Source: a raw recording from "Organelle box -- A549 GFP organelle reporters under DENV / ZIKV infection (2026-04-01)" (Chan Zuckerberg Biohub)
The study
Live human lung adenocarcinoma A549 cells, each well carrying one GFP-tagged organelle marker (SEC61B, TOMM20, EEA1 or CLTA), were imaged in 3D on a spinning-disk confocal, either uninfected or after Dengue or Zika virus was added, with two replicate wells each.

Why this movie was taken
It is one of 17 Zika fields with the SEC61B marker (wells A5, A6; this one is A6), collected to compare with uninfected and Dengue fields; it was not chosen for what it shows. Left: GFP-SEC61B, a marker for endoplasmic reticulum, as a maximum projection that may not span the cells' whole depth (gamma 0.7, fixed contrast; the brightest parts can saturate). Right: label-free phase, one plane, reconstructed from brightfield. Scale 0.352 µm per pixel. Only 4 frames, at 0, 6, 12 and 18 h after the first; filming began a few hours after virus was added, exact delay and dose not given. No channel reports which cells are infected. Cells can move, divide or detach unseen between frames. Bleaching, drift and focus are uncorrected. Fields of one well may overlap and are not independent replicates.

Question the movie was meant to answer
Do the distribution and brightness of the SEC61B signal, and the shape and number of cells, change over 18 h in a Zika-exposed well, and if so how, when and in which cells?

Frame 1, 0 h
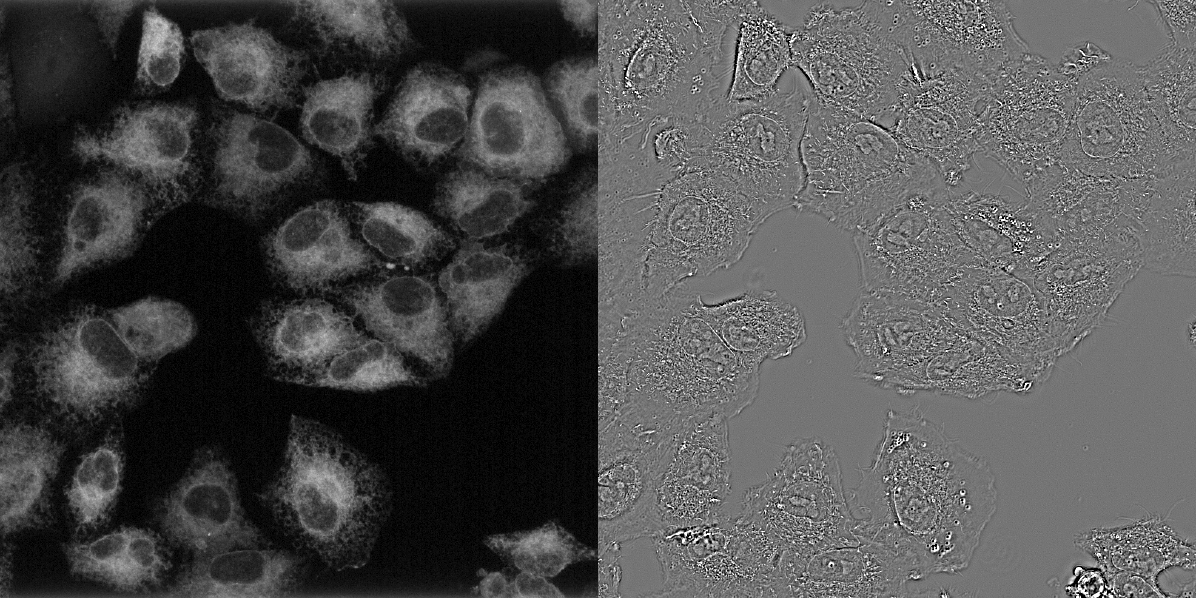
The A549 epithelial cells here have a largely ordinary-looking endoplasmic reticulum (ER), one membrane system running from the nuclear envelope through dense perinuclear ER into a peripheral network of tubules. SEC61B is a subunit of the Sec61 translocon, through which ribosomes feed new secretory and membrane proteins, so its GFP tag traces a rim around each nucleus, a bright perinuclear zone and a lace thinning toward the edge. Zika depends on this organelle: in other work its polyprotein is made and inserted there, and its RNA is copied in vesicles budded into the ER lumen, too small to resolve here. Infected cells can gather ER beside the nucleus, and some form large vacuoles and die. The movie asks whether any such remodelling appears over 18 h.

Now most cells are flat and spread, in islands with open edges and free space. Marker brightness varies between neighbours, probably through differing expression or cell thickness. One spread cell below the central island has rounded gaps in its peripheral ER, perhaps vacuoles or simply wide network meshes. Several nuclei look lobed or have a smaller round compartment alongside. One highly refractile, rounded body could be a mitotic or dying cell. With virus already present but infection unreported, none of these features identifies an infected cell.

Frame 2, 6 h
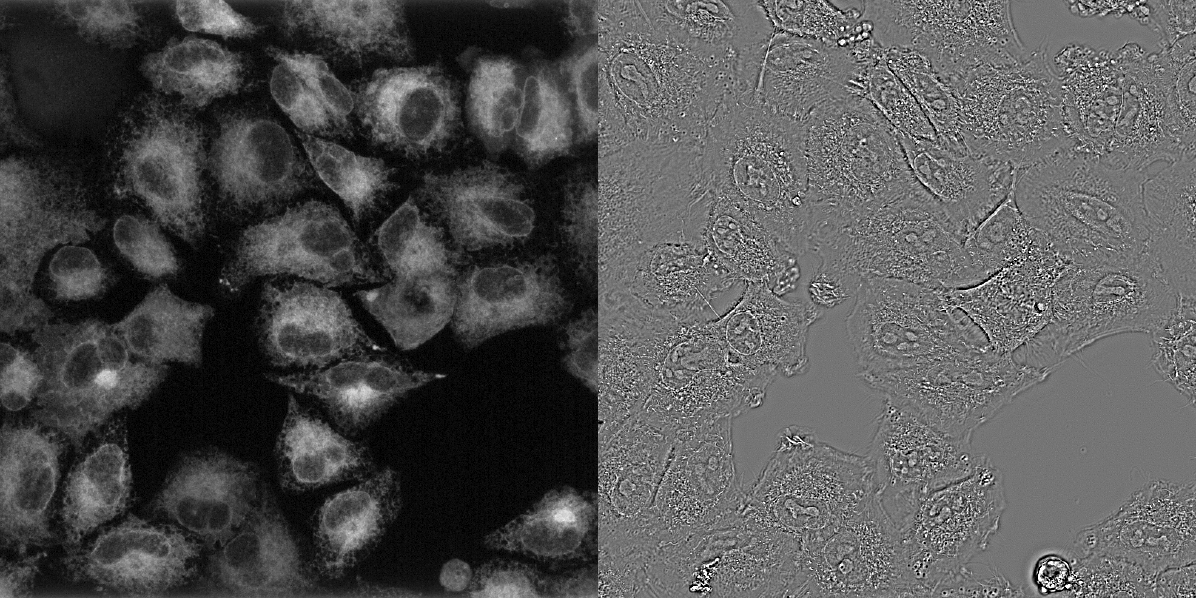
Some cells have begun gathering their ER into one compact mass. SEC61B now marks a dense patch beside the nucleus in three cells: one in the left-hand group, one at the lower edge of the central island and one near the lower-right edge. No comparable patch was visible at 0 h. In HeLa cells, Zika concentrates ER into perinuclear replication compartments that carry viral proteins and RNA (PMC10754076), so this is a candidate infection effect. Marker aggregation or locally thicker ER could look similar, and most neighbours keep a nuclear rim and peripheral lace.

The population is still spreading and dividing: cells fill much of the gap between islands. In the central island one dense cell has lost its nuclear rim and carries smooth, even ER around a dark centre, as expected in mitosis. Near the top, two similar nuclei face each other across a straight cell boundary and look like recent daughters. Closely paired nuclei also appear at upper right where one large nucleus lay, though whether a boundary separates them is unclear. Two smaller cells occupy the place of the spread cell with ER gaps, perhaps its daughters; neither shows such gaps, which weakens the vacuole idea. A refractile round body with weak, even SEC61B signal sits near the one seen at 0 h; if it is the same body, six hours is too long for ordinary mitotic rounding, so it is more likely dying or dead. Widespread death is absent.

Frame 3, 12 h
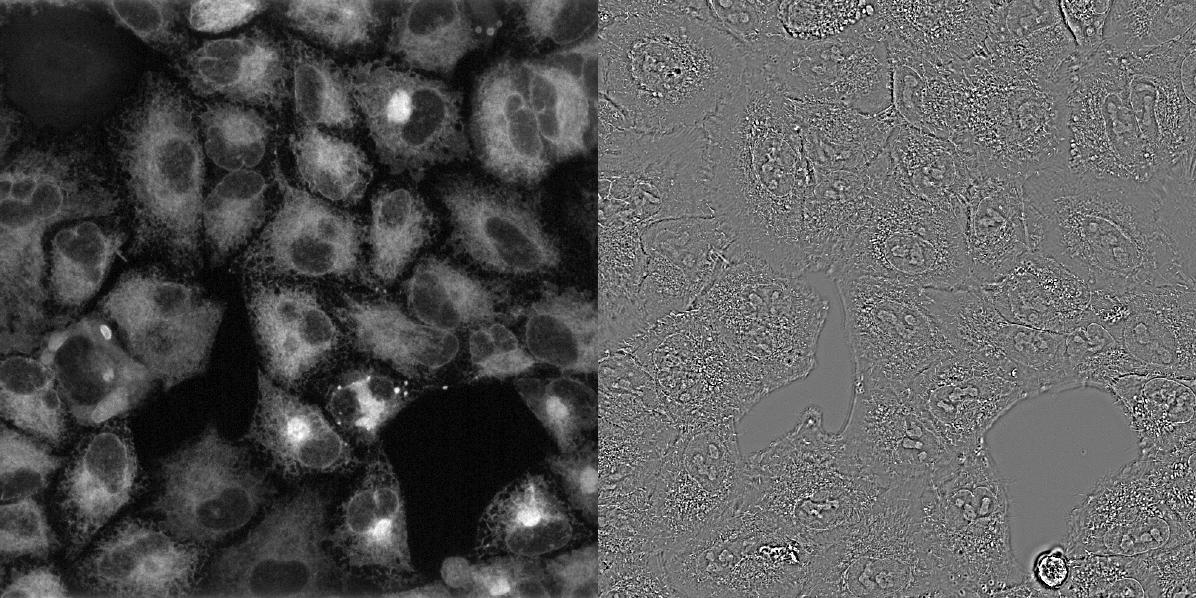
ER gathering has spread to more cells and become more pronounced. SEC61B now marks a dense juxtanuclear mass in about eight cells, against three at 6 h, most of them around the remaining lower-right gap and one isolated near the top. In the lower-right cell, coarse ER strands run into the mass through an opened peripheral network, which suggests existing membrane is being drawn inward, though new ER may add to it. The cell at the central island's lower edge now has an irregular mass between its nuclear lobes, plus bright puncta, perhaps ER fragments or marker aggregates.

The left-hand cell has changed in a different way and perhaps furthest. Its dense patch has shrunk to a small spot, and its nuclear rim and peripheral lace have given way to smooth, diffuse SEC61B signal around a rounded nucleus about 18 µm across. Separate smooth bodies, one with a bright rim, now lie at the cell's edge. Its continuous ER network therefore seems to be breaking down, or the marker is leaving it.

Unsynchronised onset with many unaffected neighbours fits infection advancing cell by cell, but no viral label shows which cells are infected. Affected cells remain attached, and the sheet keeps closing its gaps. The upper-right paired nuclei stay pressed together, so a binucleate cell and two adjoining daughters both remain possible.

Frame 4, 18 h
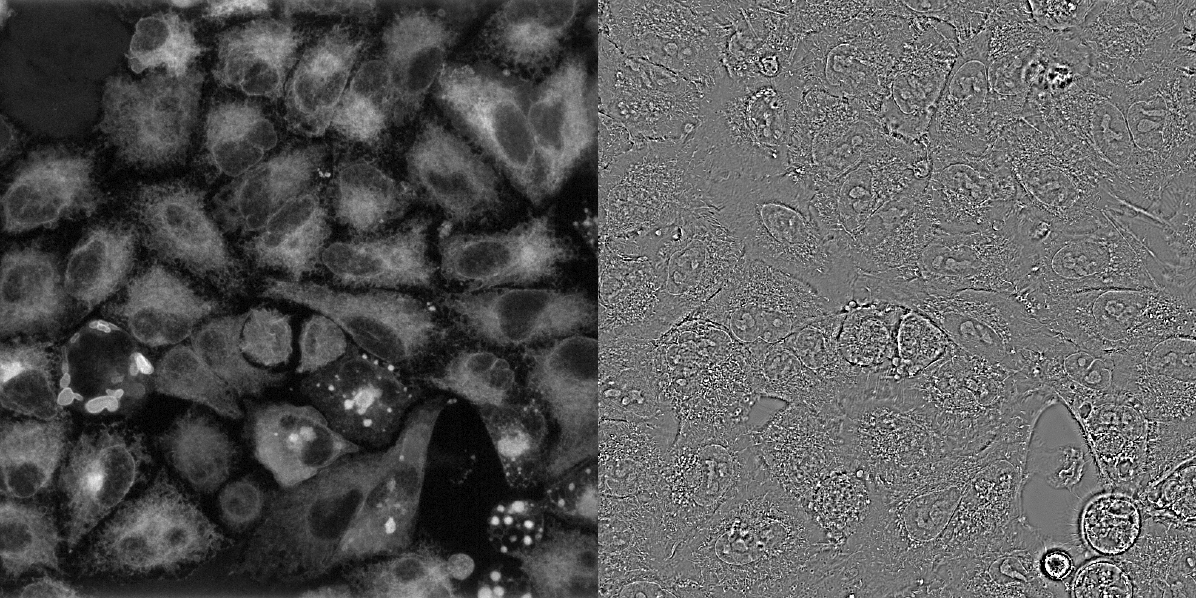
In the most affected cells, the gathered ER now appears to break down into separate compact bodies, and some of these cells round up. The cell at the lower edge of the former central island has lost most of its network, keeping an irregular SEC61B mass and scattered puncta. By position, the lower-right cell with inward strands is now a refractile sphere about 21 µm across, full of bright globules, and a second such sphere lies below it where another cell held a mass at 12 h. Both are probably dying, although mitotic rounding also makes spheres. Two cells left of the gap, which held compact masses in a lacy network at 12 h, now show smooth, even SEC61B signal with a few small bodies, so the lace is lost there too. In the left-hand cell the bright-rimmed bodies have grown and brightened while the rest of the cell dims. They ring a dark centre that still contains nucleoli and granular cytoplasm, so it is nucleus plus ER-poor cytoplasm and not an empty vacuole. The bodies could be collapsed ER, stacked membrane or aggregated marker.

Late Zika damage fits this sequence. Uninfected cells with the same marker in this experiment keep rim and lace to 18 h, which makes marker overexpression alone less likely, but infection of any one cell is unproven. The bright-mass cell near the top is no longer recognisable, its fate unseen.

Most neighbours keep a normal rim and lace. Two small, rounded, adjacent cells with bar-like nuclei look freshly divided, so proliferation continues beside the damage while the gaps nearly close.

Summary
The ER of A549 cells is one continuous membrane system for making secretory and membrane proteins, and in other work Zika concentrates it beside the nucleus for replication (PMC10754076). At 0 h, SEC61B traces nuclear rims, perinuclear ER and peripheral lace in most cells. By 6 h three cells have gathered ER into a dense patch beside the nucleus; by 12 h about eight show such masses, some with a thinned or opened peripheral network. The left-hand cell is already further on at 12 h, with rim and lace replaced by diffuse signal and smooth bodies at its edge. By 18 h several cells contain separate compact bodies, two cells beside the gap have lost their lace, and two lower-right candidates are refractile, globule-filled spheres, probably dying. This order suggests ER gathering, then fragmentation or aggregation, then rounding in some cells, although six-hour gaps make individual tracking uncertain. Meanwhile most neighbours keep ordinary ER, spread, close gaps and divide: a mitotic-looking cell and a daughter pair appear at 6 h, and two small rounded cells look freshly divided at 18 h.

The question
Largely answered for what changes, only partly for why. SEC61B distribution changes in a minority of cells: juxtanuclear masses first appear at 6 h, increase by 12 h and give way to scattered bodies or diffuse signal in some cells by 18 h. Local compact bright spots rise from 1 to 10, 16 and 29 over the four times; some lie outside cells, and one cell can hold several. Brightness rises in these structures while the rest of some affected cells dims. The typical signal within marker-positive area stays steady from 6 h on, so the rise in mean field brightness mostly reflects more cell cover; saturation and projection still prevent measuring total ER. Cell cover grows from about three quarters of the field to nearly all, through division, spreading and perhaps migration. Most cells stay flat and attached, a few affected ones round up by 18 h, and some losses may go unseen.

Three uninfected fields from two wells keep lacy ER to 18 h, with no more than five compact spots at any time. Two other Zika fields, one from the second Zika well, show the same masses, loss of lace and smooth bright-rimmed bodies, with spots rising from 3 to 14 and from 5 to 13. The sequence is therefore associated with the virus-exposed wells and is unlikely to be overexpression alone. Without an infection label it cannot be assigned to infection in any one cell, and few wells were compared.

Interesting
1. Some cells with compact bodies lose the lacy ER texture and show smooth, even SEC61B signal, as in the left-hand cell at 12 h and cells beside the lower-right gap at 18 h. The marker may be released or displaced, or the ER finely fragmented. Sure of the texture, unsure of cause. Test with a second ER marker, photobleaching and a blot for free GFP.

2. The left-hand cell's smooth, bright-rimmed bodies grow between 12 and 18 h at the edge of a dark centre that holds the nucleus and ER-poor cytoplasm. The bodies might be membrane whorls or protein aggregates. Similar bodies in both Zika wells make this a repeatable late form, but its identity is unknown. Test with a nuclear dye and correlative electron microscopy.

3. Many affected cells lie near the lower-right gap. This could mean local viral spread, shared ancestry or edge stress. Clustering is weakly supported in one field. Test with frequent imaging, end-point viral-antigen staining and spatial statistics against uninfected wells.

